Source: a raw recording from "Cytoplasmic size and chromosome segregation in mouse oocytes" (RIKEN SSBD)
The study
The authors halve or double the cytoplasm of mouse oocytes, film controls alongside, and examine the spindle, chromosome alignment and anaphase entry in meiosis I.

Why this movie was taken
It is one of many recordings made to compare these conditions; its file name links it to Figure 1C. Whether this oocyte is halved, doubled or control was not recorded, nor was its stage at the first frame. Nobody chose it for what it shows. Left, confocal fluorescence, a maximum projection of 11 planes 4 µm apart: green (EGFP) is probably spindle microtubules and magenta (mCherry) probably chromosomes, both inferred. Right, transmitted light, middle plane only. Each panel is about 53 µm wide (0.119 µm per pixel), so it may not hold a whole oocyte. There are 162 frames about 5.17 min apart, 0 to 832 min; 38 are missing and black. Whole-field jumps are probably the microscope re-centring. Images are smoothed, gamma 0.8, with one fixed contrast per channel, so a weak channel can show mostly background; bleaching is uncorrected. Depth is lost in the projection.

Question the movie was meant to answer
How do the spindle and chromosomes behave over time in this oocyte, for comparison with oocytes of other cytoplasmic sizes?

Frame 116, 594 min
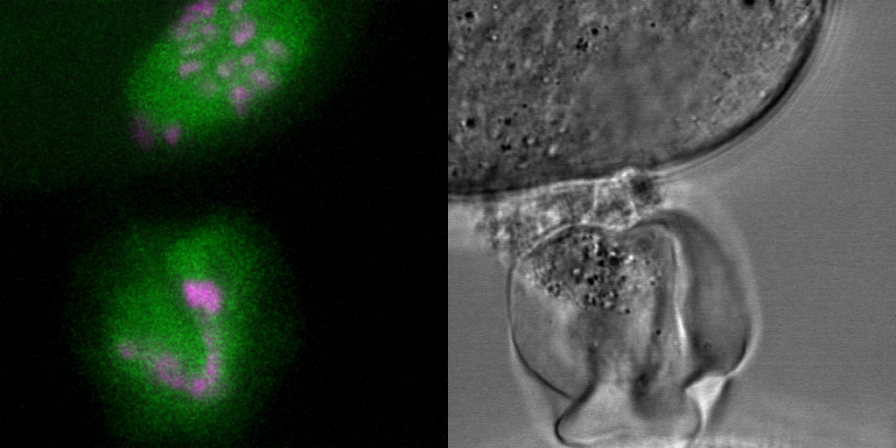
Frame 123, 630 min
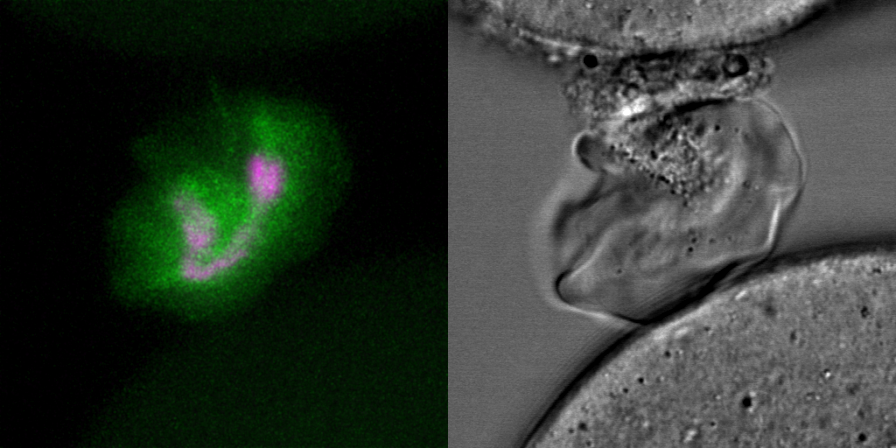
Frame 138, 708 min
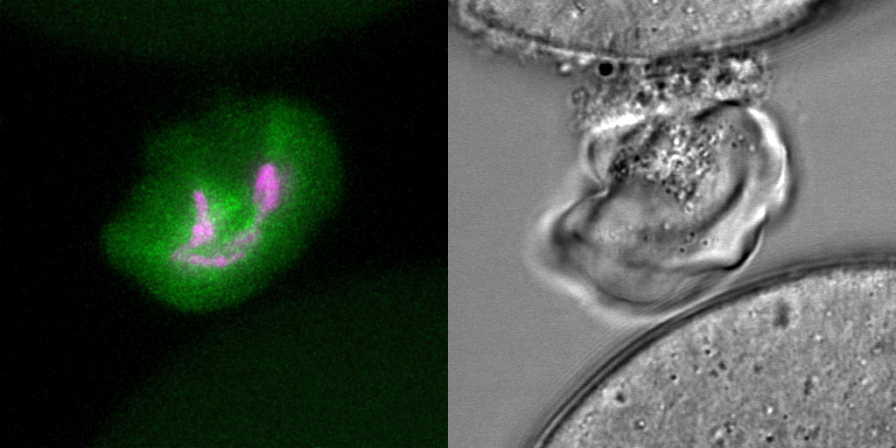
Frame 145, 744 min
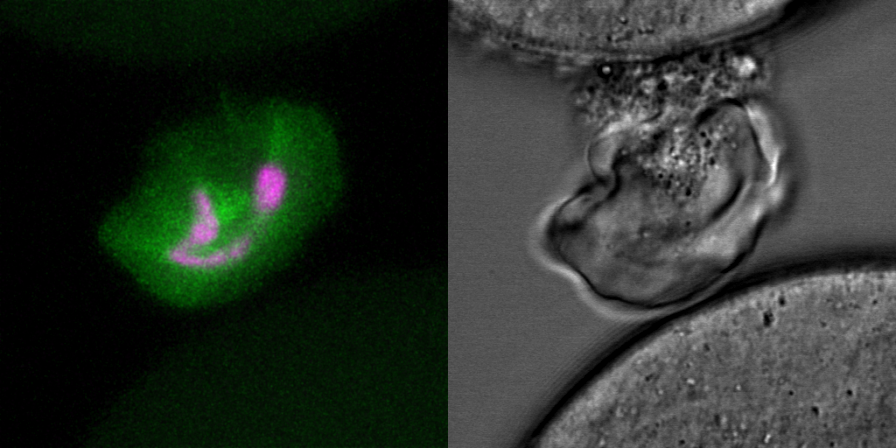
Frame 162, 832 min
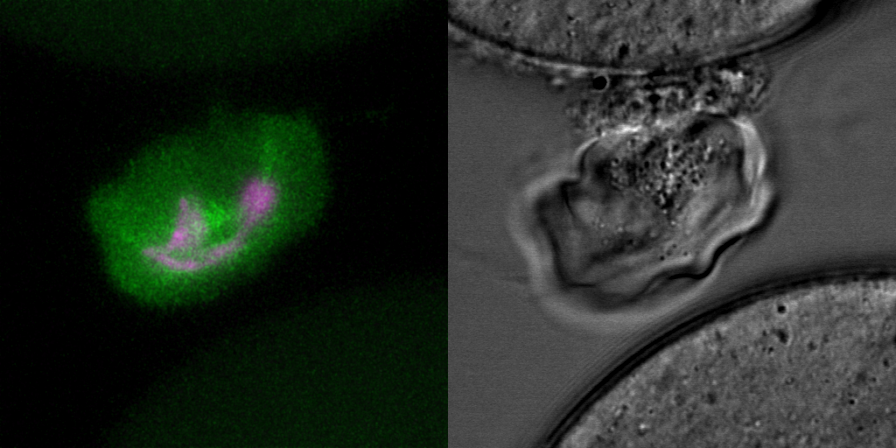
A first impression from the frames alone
Polar-body chromatin stretches into a joined V-shaped ribbon with a bulky end, instead of resolving into dyads as in the sister oocyte. SEEN: the chromatin is a compact clump at 543 min, a curved chain with a bright cluster at one end by 568 min, and a V-shaped ribbon from 594 min until 832 min. The oocyte's chromosomes, by contrast, are separate bodies at 532 and 594 min. KNOWN: chromosomes cluster at anaphase exit and must disperse again for the next division. INFERENCE: the polar body may keep its chromosomes stuck in the clustered, exit-like state without proceeding to a nucleus, and then be drawn out mechanically. This would be an intermediate state, neither interphase nor meiosis II. My notes leave individualization and stretching open; the continuous ribbon favours stretching.

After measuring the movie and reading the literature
Polar body chromosomes spread as one joined ribbon
In one mouse egg cell, the chromosomes in its tiny discarded sister cell spread into a joined, bent ribbon that lasted hours while those left in the egg came apart; in two other dividing eggs, one discarded cell also kept its chromosomes joined while it was in view, and one separated them normally.

Cause could not be tested: the recording has no marker for kinase activity, kinetochores or nuclear envelope, and only projected planes. What follows is mainly description.

After the first meiotic division, oocyte and polar body each hold a clump of chromosomes. In this one movie the polar-body clump lengthens from 7 µm at 491 min to 20 µm at 563 and about 25 µm by 600 min, bends into a V with a bulky end, and changes little to 832 min (similarity 0.94 between frames 138 and 162). The observation is confirmed.

At half the local brightness the ribbon is one to three pieces in every sampled frame, while the oocyte in the same images gives six to nine. Blurring separated chromosomes by up to 0.42 µm still leaves three to six pieces, so ordinary defocus is unlikely to have made the ribbon. Overlap in the projection could still join neighbours, and the count also calls some ordinary groups joined, including L33's oocyte in three frames. "Joined" is seen; "fused" is not.

In two other dividing oocytes the polar bodies disagree. L2's stays a coherent band in ten of ten frames until it leaves view; L33's separates its chromosomes on a bipolar spindle. So two of three polar bodies did not visibly separate, and the lasting V occurs in one of three. L37 never divides.

The favoured account (45%) is a stalled entry to the second division: chromosomes spread, no bipolar spindle becomes visible, and they remain a touching chain. Both joined polar bodies lack a visible spindle and the separated one has it. Against this, the green shape in this movie is not distinguishable from a spindle until 620 min, after the ribbon has formed. A missing spindle may thus be consequence, not cause.

The first reader's account, lasting exit-type sticking with mechanical drawing-out (28%), remains open. The polar body lags the oocyte, which suits it; a doubling of area and the beads do not. Whether lengthening precedes folding is by eye only: the cell was already wrinkled, and outline solidity shows no change. Degeneration (15%) and return to interphase (7%) lack direct evidence but are not excluded.

The source paper was not readable; its abstract does not mention polar bodies. The nearest opened paper, PMC4418673, shows drug-treated oocytes, not polar bodies, failing to enter metaphase II. What remains is a live untreated polar-body case. Polar bodies are doomed cells, so variable failure is unsurprising, and interest is modest.

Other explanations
1) First reader's version: chromosomes stay stuck by exit-type clustering and are drawn out mechanically (about 28%). For: joined for about 280 min, bulky end, thin neck, PB lags the oocyte. Against: area doubles as length grows; beads appear. The argument that lengthening (11 to 20 µm, 543-563 min) precedes folding of the PB (574-584) is by eye in one plane; the cell was already wrinkled at 420-500 min and outline solidity shows no drop (0.87-0.94, frames 106-118), so this test is weak. Pulling by microtubules is not excluded and overlaps the favoured account. 
2) Degenerating polar body (about 15%). For: wrinkled, clear, granular clump, frozen shape. Against: wrinkling long precedes the ribbon; green signal retained; no chromatin fragmentation. No viability marker. 
3) Return to interphase (about 7%). Diffuse microtubules fit; no round nucleus in 4 h argues against, but no envelope marker. 
4) Projection making separate, touching chromosomes look joined (about 5% for the whole effect; it certainly could join neighbours). Same-image oocyte and blur control argue against, but a line of chromosomes seen edge-on or at different depths cannot be excluded without the planes.

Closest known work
Nearest opened: PMC4418673 (passages): nicotinamide or flavopiridol in mouse oocytes gives, in the OOCYTE after polar-body extrusion, a diffuse microtubule network, lasting central spindle and decondensed chromatin in a nucleus. Same: failure to enter metaphase II with disordered microtubules. Differs: drug-treated, oocyte side, nuclei, fixed cells. 
PMC8786303 (passages): review; chromosomes cluster at exit, and Ki-67 loss leaves an immobile mass with poor spindle assembly in somatic cells. 
PMC2556383 (passages): partial TPX2 depletion gives a small spindle in the oocyte after extrusion. 
PMC3179692 (passages): polar bodies designed for apoptosis; extrusion mechanics. 
What is left as new: only the untreated polar-body side followed live, with one joined V ribbon beside a separated oocyte. Other hits judged from titles and openings. From memory, unchecked: variable first-polar-body chromosome states in mice are long known.

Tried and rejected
Modulation as a separation test: overlaps. Integrated magenta as a conservation test: wanders 360-700 with depth and focus. Green solidity as a test of missing spindle during ribbon formation: does not discriminate before 620 min; L2's oocyte at frame 121 also scores low (0.76) because two objects merge. PB outline solidity as a test of folding: no change, and thresholds sometimes merge neighbours. PB size: projected area about 480-590 µm² in main; no volume available and the cell is folded. My earlier wording that the PB starts spreading at roughly the oocyte's time is withdrawn: it lags. Similarity dip at 145: crop fault, repaired.

